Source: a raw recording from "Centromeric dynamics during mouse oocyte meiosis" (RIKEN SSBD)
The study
The collection holds confocal time-lapses of mouse oocytes in meiosis, on SUMO, PIAS ligases, Sgo2 and PP2A at centromeres, and on centromeric cohesion.

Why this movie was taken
It is one of several recordings of oocytes expressing tagged SUMO1, SUMO2 or SUMO3 in the conjugatable (gg) form; here it is SUMO2, going by the folder name. No treatment is stated; the genotype is not given. Left panel: maximum projection of 10 planes 2.7 µm apart, so depth is lost. Green is tagged SUMO2 ("NG" in the file name may mean mNeonGreen); magenta is probably H2B-mCherry, marking chromosomes, but is not named for this set. Right panel: transmitted light, middle plane only. Scale 0.085 µm per pixel, field 30 µm. 59 frames about 10 min apart, 0 to 581.2 min; 35 are missing and black, so events may fall in gaps. The meiotic stage at time 0 is not recorded. Whole-field jumps are probably microscope re-centring. Images are smoothed, gamma 0.8, with one fixed contrast per channel for this movie; a weak channel can show mostly background. Bleaching is uncorrected.

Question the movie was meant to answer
Where is tagged SUMO2 in the oocyte relative to the chromosomes, and does its location or brightness change over the recording?

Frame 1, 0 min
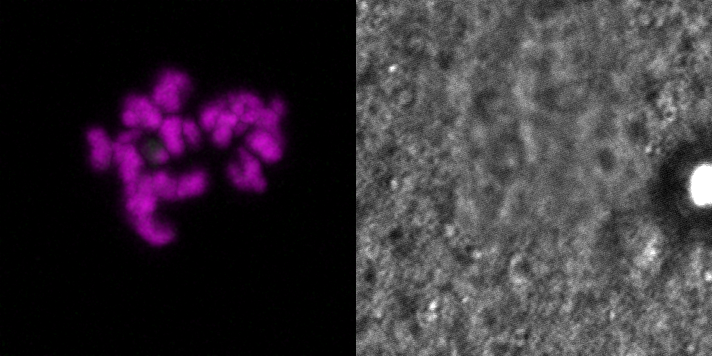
A mouse oocyte in meiosis must pair off and separate its 20 bivalents, each made of two homologous chromosomes joined by crossovers and by cohesin along the arms. In other work, Sgo2 brings PP2A to pericentromeres, protecting cohesin there from separase so that sister chromatids stay together until meiosis II. SUMO2 is a small protein that ligases such as the PIAS family help attach to target proteins, changing their binding or location. This oocyte carries tagged, conjugatable SUMO2, so the recording asks whether SUMO2 gathers at centromeres, chromosome arms or the spindle, and when. The tag alone cannot separate conjugated from free SUMO2.

The chromosomes, marked probably by H2B-mCherry, are already condensed into thick, separate or touching bodies, scattered in a loose, uneven cluster with no metaphase plate. Around them the cytoplasm is smoother and poorer in granules, with no nuclear outline visible, which suggests that the nuclear envelope has broken down and a spindle is probably assembling. Early prometaphase I fits best. SUMO2 is concentrated in a patch roughly 2 µm wide in a gap among the chromosomes, perhaps a remnant nuclear or nucleolar body. It also coats the chromosomes themselves, weakly and unevenly but well above the nearly dark cytoplasm between them. In fixed mouse oocytes SUMO2/3 likewise gathers on chromatin after nuclear envelope breakdown (PMC11496499). Distinct centromeric foci cannot be picked out.

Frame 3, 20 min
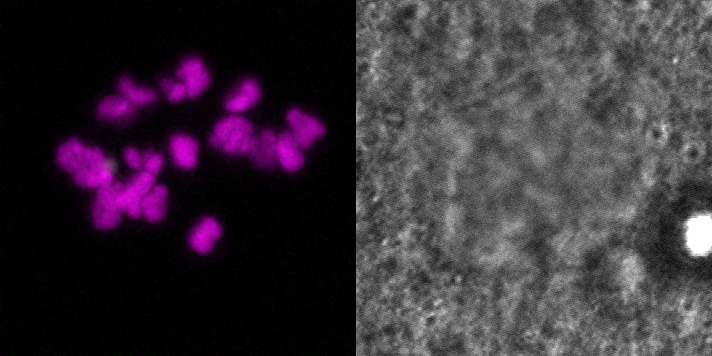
The bivalents are spreading apart and becoming more distinct. At 0 min many were joined in chains and clumps; now several stand alone as short, compact bodies with clear cytoplasm between them, and one lies well away from the rest. Continued condensation and resolution of contacts between neighbouring chromosomes probably contribute. In other mouse oocyte work, microtubules growing from many acentriolar organising centres form a ball and push chromosomes toward its surface, so this dispersal fits early prometaphase I. The granule-poor zone around the chromosomes persists, consistent with a growing spindle, but microtubules are unlabelled and no plate or clear spindle axis has formed.

The chromosomes are losing their SUMO2 coat: its excess over the surrounding cytoplasm has dropped to less than half of that at 0 min, so SUMO2 or its conjugates are probably leaving chromatin or being removed. The SUMO2 patch is smaller, about 1.4 µm, but no dimmer, and now abuts the edge of a chromosome clump. A nuclear or nucleolar remnant may be shrinking, and its contact with chromatin could be a projection effect. No centromeric foci are distinct.

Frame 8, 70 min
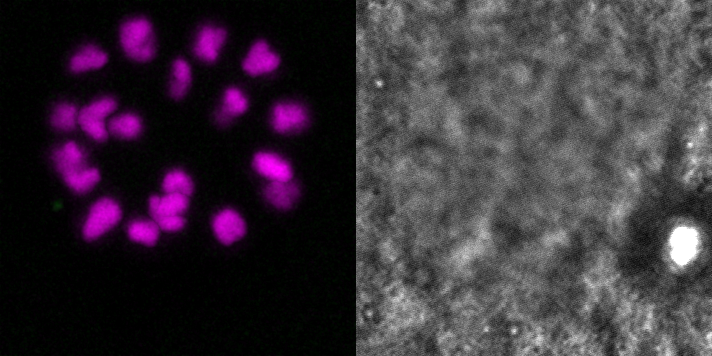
The spindle region has probably grown into a ball that carries the bivalents outward. Most of the dense clumps have come apart, and about 20 bodies can now be told apart, as expected if the bivalents are still intact. Most lie around a nearly empty centre in a ring roughly 20 µm across. The area the set covers has doubled since 0 min; over half of that growth had come by 30 min, mainly along one direction, and the rest of the rounding out fell in the unrecorded gap before 70 min. In other mouse oocyte work, chromosomes move to the surface of the microtubule ball and then form a prometaphase belt at the rim of the future spindle equator (PMC12457643). A belt seen end-on or a hollow shell flattened by projection could both give this picture; a few bodies inside the ring leave either possible. No plate has formed.

The SUMO2 coat on the chromosomes, almost gone at 30 min, is now undetectable, so chromatin has shed it while the bivalents dispersed. The SUMO2 patch has left the chromosome it overlapped at 30 min; a smaller spot lies just outside the ring, perhaps its displaced remnant or an unrelated cytoplasmic body.

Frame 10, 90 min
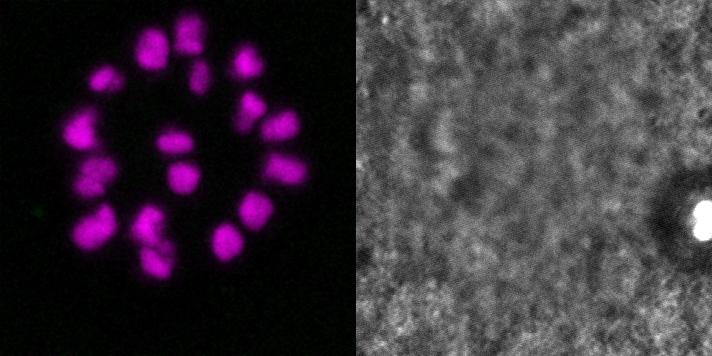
The bivalents remain in prometaphase, spread over a region still roughly 20 µm across, so the main outward dispersal has slowed and the oocyte is rearranging them within that space. Close groups seen at 70 min have loosened, leaving bodies more evenly spaced around the ring. About 17–18 can be told apart, and the lower count is probably due to overlap in projection, not loss. Microtubules and chromosome-bound motors probably drive these movements, but neither is labelled.

Two bivalents now lie near the ring's centre, where there was a gap. They could have moved inward, or be sitting on the upper or lower surface of a microtubule ball. This weakens the simple picture of a belt seen end-on and slightly favours a shell, although a belt with a few stragglers remains possible. No plate has formed.

SUMO2 persists only as a barely detectable spot outside the ring, fainter than before. It shows no enrichment on centromeres, arms or the presumed spindle region at this contrast, so dispersal proceeds without a visible SUMO2 build-up there.

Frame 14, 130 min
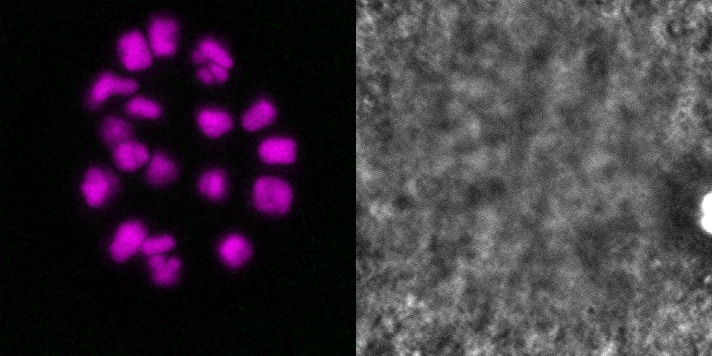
The oocyte is still in prometaphase I, and its bivalents are being rearranged instead of pushed further out. The set spans about 18 by 23 µm, slightly narrower than at 90 min but just as long, and about five or six bivalents now lie inside the former ring, one side of which has become crowded. This further weakens the picture of a belt seen end-on. The bivalents may be spread over a ball-shaped spindle, the spindle may have tilted, or some chromosomes may have begun moving inward; a flattened projection and the 40 min gap cannot separate these. There is no plate, so stable biorientation of the whole set is unlikely yet.

About 18–19 bodies can be told apart, consistent with 20 largely intact bivalents and some overlap. A few show lobes or narrow clefts, perhaps between chromosome arms or overlapping neighbours, so these are not evidence of separation.

The SUMO2 spot outside the ring is no longer detectable, and no SUMO2 signal has replaced it at centromeres or arms. The dim cytoplasmic SUMO2 signal has been rising since 0 min, probably as more tagged protein is made, so bleaching alone is an unlikely reason for these losses. Dispersal or movement of the spot out of the imaged planes could explain its loss.

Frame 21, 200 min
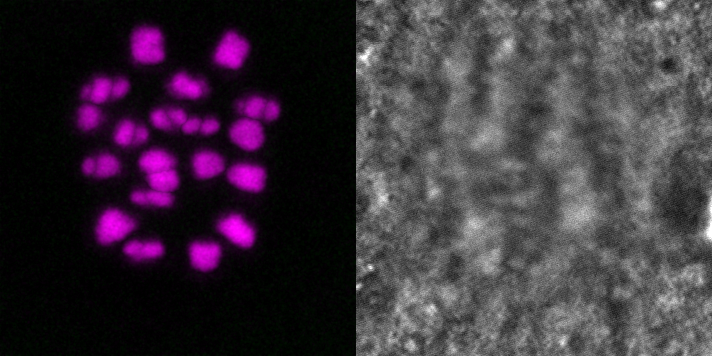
The oocyte is still in prometaphase I, but its bivalents are taking on a clearer, partly shared orientation. About eight now appear as two or more rounded lobes parted by narrow clefts, most lying with their long axes in roughly the same direction, where at 130 min they were mostly plain blocks at varied angles. Attachment to a more organised bipolar spindle could turn them this way, and continued condensation could sharpen the clefts. The lobes may be paired homologues or chromosome arms. Faint streaks in the granule-poor zone run roughly across these long axes; if they are spindle fibres, simple pole-to-pole stretching would not explain the alignment.

About 20 bodies can be counted, so the bivalents are probably still intact. They occupy about 17 by 21 µm, slightly less than before, and more now fill the interior, so the ring has largely gone without a plate forming. SUMO2 remains undetectable on the chromosomes or between them at this contrast.

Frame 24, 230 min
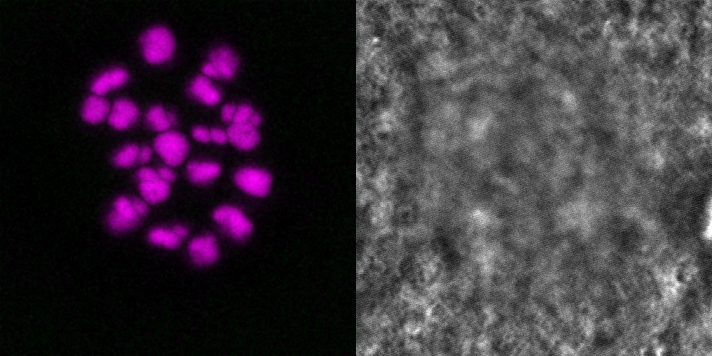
The oocyte remains in prometaphase I, still repositioning its bivalents without gathering them into a plate. They span about 16 by 20 µm, barely less than at 200 min, but several now touch or overlap in small groups with wider gaps between. Roughly 19–20 bodies can still be told apart.

The partly shared orientation has loosened. Some two-lobed bivalents keep their earlier alignment, but others are tilted in different directions, so the alignment at 200 min was probably not stable biorientation. Kinetochores may be losing and remaking microtubule attachments, as in other mouse oocyte work, although rotation of the spindle would also change the projected angles. The faint streaks have gone, which weakens their reading as spindle fibres unless the spindle has tilted out of the middle plane.

A small bivalent near the centre, probably the same one as before, still has its two lobes about 1.5 µm apart, giving no sign of separation. SUMO2 remains undetectable on chromosomes or between them.

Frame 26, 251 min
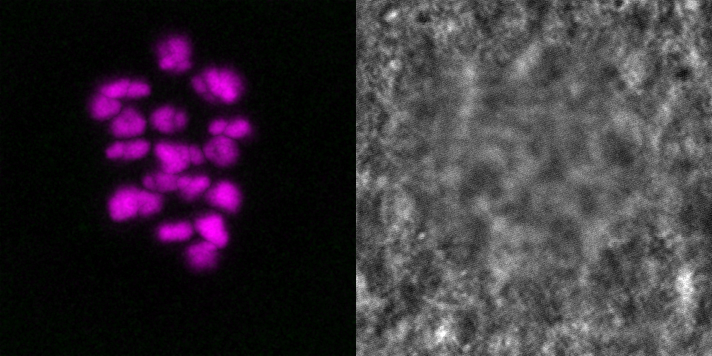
The bivalents are lining up again along one shared axis and drawing closer together, so the oocyte seems to be moving from prometaphase I towards congression. At least seven two-lobed bivalents now lie nearly parallel, and the set has narrowed along that same direction from about 16 to 14 µm while staying about 20 µm across it. That is what a bipolar spindle should produce if it runs along the bivalents' long axes: homologues pulled towards opposite poles, with the bivalents moving towards its equator. This return towards the alignment seen at 200 min suggests a lasting spindle axis with unstable attachments at 230 min, although spindle rotation could still contribute.

Bivalents are still several deep along that axis, so there is no plate yet. About 17 bodies can be told apart, with more overlap than before, and paired lobes remain together, giving no sign of homologue separation. SUMO2 shows two very faint specks at one side of the set, one overlapping a bivalent and one beside it. The other bivalents carry none, so these are more likely small cytoplasmic bodies than centromeres, and this ordering occurs without a general SUMO2 build-up on chromosomes.

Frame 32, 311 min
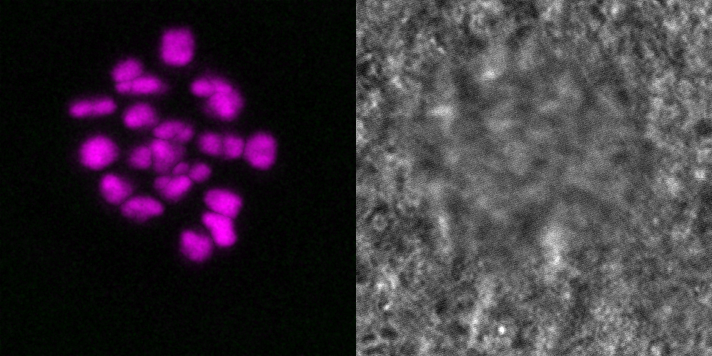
The oocyte has lost the narrowing seen at 251 min, and its bivalents have spread out again along the presumed spindle axis, from about 14 to 17.5 µm. Most of this had happened by 301 min, while the span across the axis stayed near 20 µm. The earlier reading of a move towards congression was therefore premature: that narrowing was transient, or partly an effect of viewing angle.

Roughly six elongated or two-lobed bivalents still lie close to the shared axis, so a spindle axis probably persists. Others are tilted, and rounded bodies sit at both sides, perhaps bivalents turned towards the viewer. Bivalents may still be losing and remaking kinetochore attachments, being drawn poleward and pushed back, although spindle tilt could also widen the projection.

About 19–20 bodies can be told apart, and the small two-lobed one near the centre keeps its lobes within 2 µm, giving no sign of homologue separation. SUMO2 remains undetectable on chromosomes or between them.

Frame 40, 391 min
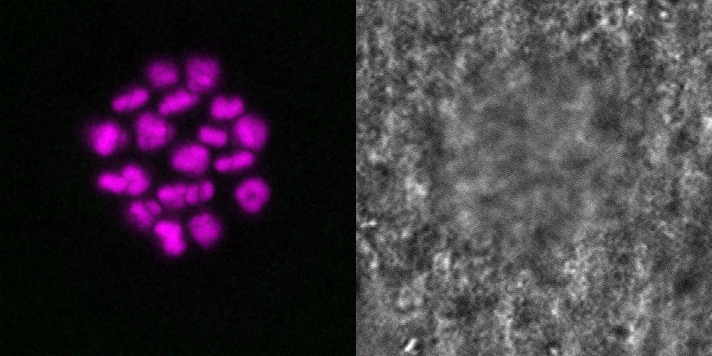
The oocyte is drawing its bivalents closer together in both directions and has begun to put SUMO2 back on them. It is in late prometaphase or perhaps metaphase I. The set shrinks from about 17.5 by 20 µm to 15.5 by 17 µm, with 351 min intermediate. At 251 min it narrowed only along the presumed spindle axis, so this is not simple congression seen from the side. A smaller spindle, or one tilting towards the viewer, could explain it.

The bivalents are also more evenly spaced: the crowded central group has opened, and three bodies touching at one edge at 351 min have largely separated. About six elongated bivalents still lie near the shared axis, while rounded ones may point towards the viewer. No edge-on plate is visible, but a plate seen obliquely or face-on could look like this and cannot be excluded.

About 19 bodies can be told apart. One at the edge has a hollow centre, as expected for a ring bivalent with two crossovers, and there is no sign of homologue separation. SUMO2 is now slightly brighter on the bivalents than in the cytoplasm between them, an excess barely detectable at 351 min. It is too weak to assign to centromeres or arms.

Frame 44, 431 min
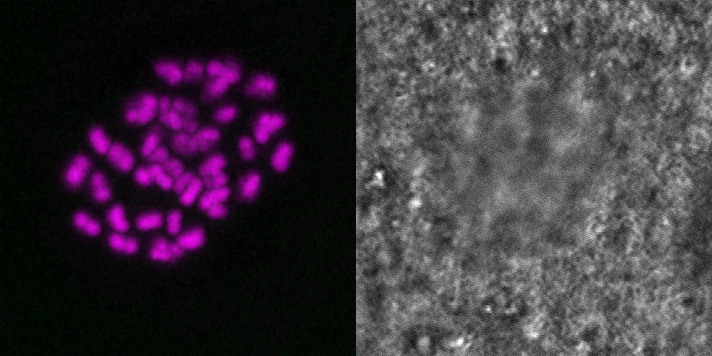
The oocyte has entered anaphase I: its bivalents have come apart into homologues. Through 421 min about 20 bulky bodies persisted, some more deeply cleft, but by 431 min there are roughly 35–40 smaller ones, close to the 40 expected if every bivalent has split. Such abrupt, near-synchronous separation fits APC/C activating separase, which cleaves arm cohesin and releases crossovers. Many products are short rods about 2 µm long, often two-lobed, as expected if sister chromatids remain joined at protected pericentromeres, although overlap prevents an exact count.

The homologues have not formed two clear poleward groups. They spread over about 21 by 14 µm, with a crowded central band and arcs around it. Two sets could overlap in projection if the spindle points towards the viewer, which would also hide a preceding plate; alternatively, alignment may have been poor and segregation disordered.

SUMO2 kept accumulating on the bivalents before they split. By 421 min its excess over the cytoplasm between them is about twice that at 391 min and forms faint streaks and puncta, some of which may be centromeric. It remains on the separated homologues, a little weaker, so SUMO2 loading precedes separation.

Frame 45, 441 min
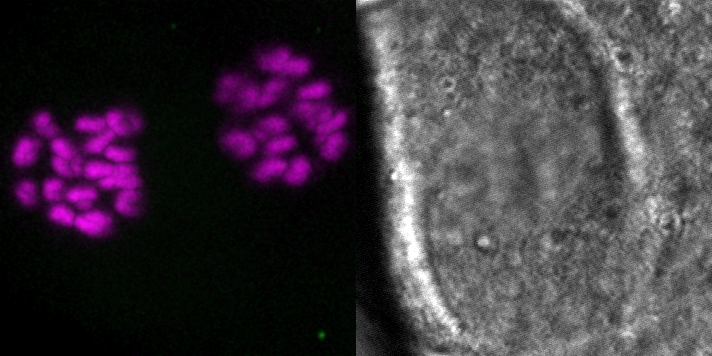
The oocyte has separated its homologues into two sets, with centres about 18 µm apart and a chromosome-free gap between them. Each set is about 11–12 µm across, with roughly 16–20 bodies resolved, consistent with 20 per pole plus overlap. This weakens the 431 min suggestion of disordered segregation: two sets probably overlapped in projection. Shortening kinetochore fibres and midzone elongation probably separated them, but if the axis also tilted into view, the apparent speed is inflated.

Many chromosomes remain two-lobed rods, compatible with sisters still joined at their centromeres. Both sets are loose and broad even along the separation axis, so they may be discs seen obliquely. Curved cell boundaries now in view suggest a spindle near the cortex and perhaps an emerging polar body, but re-centring or refocusing could have exposed them, and cytokinesis is unproven.

SUMO2 rides with the chromosomes: both sets carry a weak, punctate signal above the cytoplasm, clearer on one set, perhaps because it lies in better focus. Centromeres are plausible sites but have no marker here. A few brighter specks lie away from the chromosomes, perhaps cytoplasmic bodies, and no distinct SUMO2 structure marks the midzone.

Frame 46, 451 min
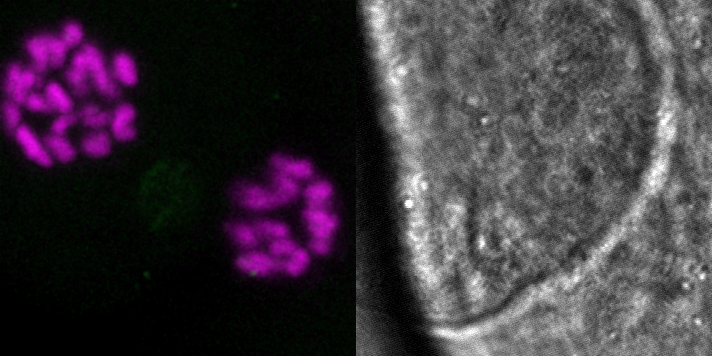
The oocyte is carrying its homologue sets further apart in late anaphase I, and tagged SUMO2 has now gathered between them as well as on them. Set centres move from about 18 to 21 µm apart, slower than the separation by 441 min, and probably reflect continued midzone elongation. Their connecting line turns by roughly 45°, through spindle rotation or movement of the whole cell.

SUMO2 forms a faint, hazy patch about 5–6 µm wide, within the chromosome-free gap but somewhat off the direct line between sets. It probably marks the central spindle, where SUMO or its conjugates could help organise midzone proteins; in worm oocytes, SUMO concentrates there during anaphase (PMC6679583). Antibody staining of mouse anaphase I oocytes found SUMO2/3 only on chromosomes (PMC11496499), so this pool may be brief or easier to see with a tag. A refocus could also have exposed it.

Both sets carry SUMO2 along the rods, with a few brighter spots, and one set is much more enriched than at 441 min. The chromosomes remain condensed rods, some elongated or V-shaped, perhaps with trailing arms. One set overlaps a curved cell boundary in projection, but no furrow is resolved between the sets, so polar body extrusion remains unproven.

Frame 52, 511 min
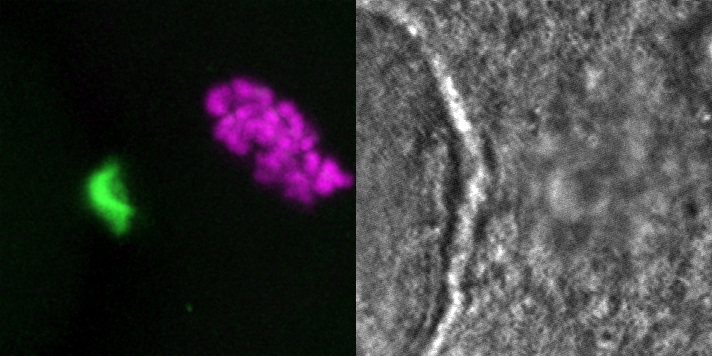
The oocyte is dividing unequally to form the first polar body, and tagged SUMO2 concentrates both at the closing junction and on the segregated chromosomes. At 481 min the homologue sets lay at least 26 µm apart on either side of a cell boundary, strengthening the case for polar body extrusion, which was unproven at 451 min; complete abscission is not shown. SUMO2 condensed from a faint haze into a narrow crescent on that boundary by 481 min, then became much brighter by 511 min, when it is about 7 µm long. This progression makes refocusing alone unlikely. The cleavage furrow is probably compacting the central spindle into a midbody. The crescent bulges towards the polar body, like the cap described on mouse meiotic midbodies (PMC10654508).

On the oocyte side, the chromosomes have gathered into a band about 14 by 7 µm, still condensed. They are probably still clustered after anaphase or assembling on a meiosis II spindle, although a disc turned edge-on could look similar. Their SUMO2 is the strongest yet: it covered both sets at 481 min, and by 511 min it is resolved into several bright foci within the band, probably some at centromeres. The other set is out of view.

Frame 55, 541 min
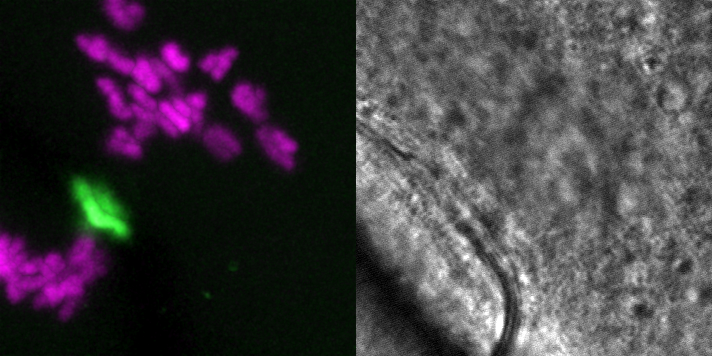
The oocyte appears to have entered prometaphase II. The compact chromosome band seen at 511 min has opened into at least 15 distinguishable bodies, scattered over about 19 by 14 µm, with one cut off by the frame. That band was therefore probably the clustered post-anaphase set, not a forming plate. New spindle microtubules may be pushing the chromosomes apart, although a turn of the set would exaggerate the spread. Several chromosomes show two parallel rods or a V, as expected for sister chromatids still held at their centromeres by protected cohesin.

The other homologue set is back in view across the curved cell boundary, in what is now very probably the first polar body. It stays more tightly clumped but still condensed, so neither set has formed a nucleus.

SUMO2 persists at the boundary between them as a bar about 7 µm long, little changed in brightness and now sharper along the polar-body side. This fits a lasting midbody; abscission remains unproven. The oocyte chromosomes have meanwhile lost most of the SUMO2 they carried at 511 min, keeping a weak excess with a few small foci. Their SUMO2 therefore falls as the set reopens, while the midbody pool stays.

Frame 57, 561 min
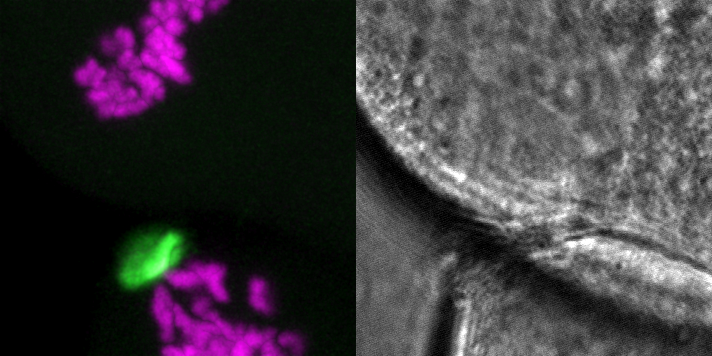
The oocyte and polar body have moved further apart, and the SUMO2-rich midbody has gone with the polar body. At 541 min SUMO2 lay about 3 µm from the nearest oocyte chromosome. Now the gap is about 10 µm, while the polar-body chromosomes touch the midbody in projection. SUMO2 also sits just outside the edge of the oocyte's faint cytoplasmic signal, where the cell boundaries converge. This suggests abscission is near or complete on the oocyte side, although a thin bridge could go unseen.

The whole arrangement has turned, so rolling of the cells probably adds to these changes. Rolling may also explain why SUMO2 now looks like a bright bar backed by a wider, dimmer cap.

The oocyte chromosomes look more crowded, perhaps as they reassemble on a meiosis II spindle, but part of the set is out of view and no plate is resolved. They still carry a weak SUMO2 excess over the rising cytoplasmic signal, similar to that at 541 min. The polar-body set has loosened into splayed, still-condensed rods, with little SUMO2 that can be told from the midbody's glow.

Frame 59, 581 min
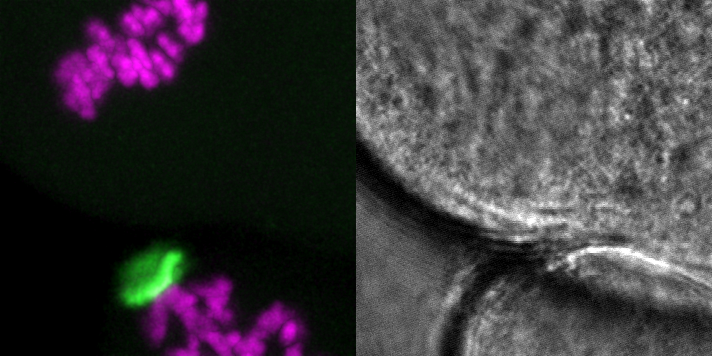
The oocyte is probably ordering its chromosomes on a meiosis II spindle, moving through prometaphase II. The crowded cluster has become a band about 14 by 5 µm, with several rods now lying parallel and crossing it obliquely. This is as expected if sister kinetochores are attaching to opposite poles of a spindle running across the band. Rotation could reveal the same arrangement, and part of the set is out of view, so metaphase II is not established.

The SUMO2-rich midbody persists beside the polar body. Its bar and dimmer cap survive as the gap to the oocyte chromosomes widens only slightly, to about 12 µm, so they are probably parts of a disc or cup seen obliquely. Polar-body chromosomes remain condensed.

SUMO2 on the oocyte chromosomes has faded almost into the cytoplasmic signal. Over the recording, chromosomal SUMO2 is lost in early prometaphase I, returns from about 391 min, peaks after anaphase I and falls again in prometaphase II, while a second pool moves from the anaphase midzone to the midbody. Some late foci may be centromeric, but there is no centromere marker to show it.

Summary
The oocyte must hold its 20 bivalents together until the spindle can separate homologues, then discard one set in a small polar body. It starts in probable early prometaphase I with clumped, condensed chromosomes weakly coated in SUMO2. By 70 min these have lost the coat and spread around a nearly empty centre, probably pushed outward by a growing microtubule ball. From 130 to 421 min about 20 bivalents keep being rearranged. Their partly shared orientation at 200 and 251 min loosens again, as expected if kinetochore attachments are still being remade. No edge-on plate is seen, though one facing the viewer late on cannot be excluded. SUMO2 returns to the bivalents from about 391 min.

Homologues have separated by 431 min, and two sets lie about 18 µm apart at 441 min. Sister chromatids probably stay joined by protected centromeric cohesin. SUMO2 strengthens on both sets and appears between them at 451 min, then concentrates at the division site by 481–511 min. The polar-body side keeps this probable midbody. Oocyte chromosomes scatter by 541 min, losing most of their SUMO2, and form a band by 581 min, probably in prometaphase II.

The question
Both the place and the brightness of SUMO2 change, in two pools. The chromosomal pool is present at 0 min, falls by 20–30 min and is undetectable at 70–130 min. It is barely detectable at 351 min, clear by 391–421 min, strongest at 481–511 min, with distinct foci at 511 min, and weak again by 541–581 min. The second pool is a midzone haze at 451 min that becomes a bright midbody crescent by 511 min and persists to 581 min. A small patch among the early chromosomes shrinks and is gone by 130 min. The dim cytoplasmic signal rises throughout, so bleaching does not explain the losses.

The chromosomal signal is far dimmer than the midbody and is nearly hidden by a contrast set for it. Some foci are probably centromeric, but there is no centromere marker, and free and conjugated SUMO2 cannot be distinguished.

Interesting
1. SUMO2 leaves chromosomes in early prometaphase I, returns before homologues separate and peaks after anaphase I. Sister SUMO2 recordings also show early loss and late return, and a SUMO1 recording shows SUMO on chromosomes beside a bright midbody crescent, so this is probably a shared SUMO cycle. Confidence is fairly high for the timing, low for its cause, which could be a changing balance of PIAS ligases and SUMO proteases. A centromere marker and non-conjugatable SUMO2 would test where and how it loads.

2. The probable midbody stays beside the polar body as the oocyte moves away (561–581 min), so the oocyte may shed SUMO2-rich midbody material. Its early crescent bulges towards the polar body, like the described meiotic midbody cap (PMC10654508). Confidence is moderate, since the cells roll and a thin bridge could be missed. Membrane and tubulin markers with full-depth imaging would test it; a SUMO E1 inhibitor would show whether enrichment needs conjugation.

3. The early SUMO2 patch disappears as bivalents disperse, perhaps a nuclear or nucleolar remnant dissolving. In one sister recording that starts earlier, SUMO2 fills a large round body ringed by chromatin, then only a small spot remains. Confidence is low to moderate, because movement out of the imaged planes could also explain the loss. A nucleolar marker and a tag-only control would test it.

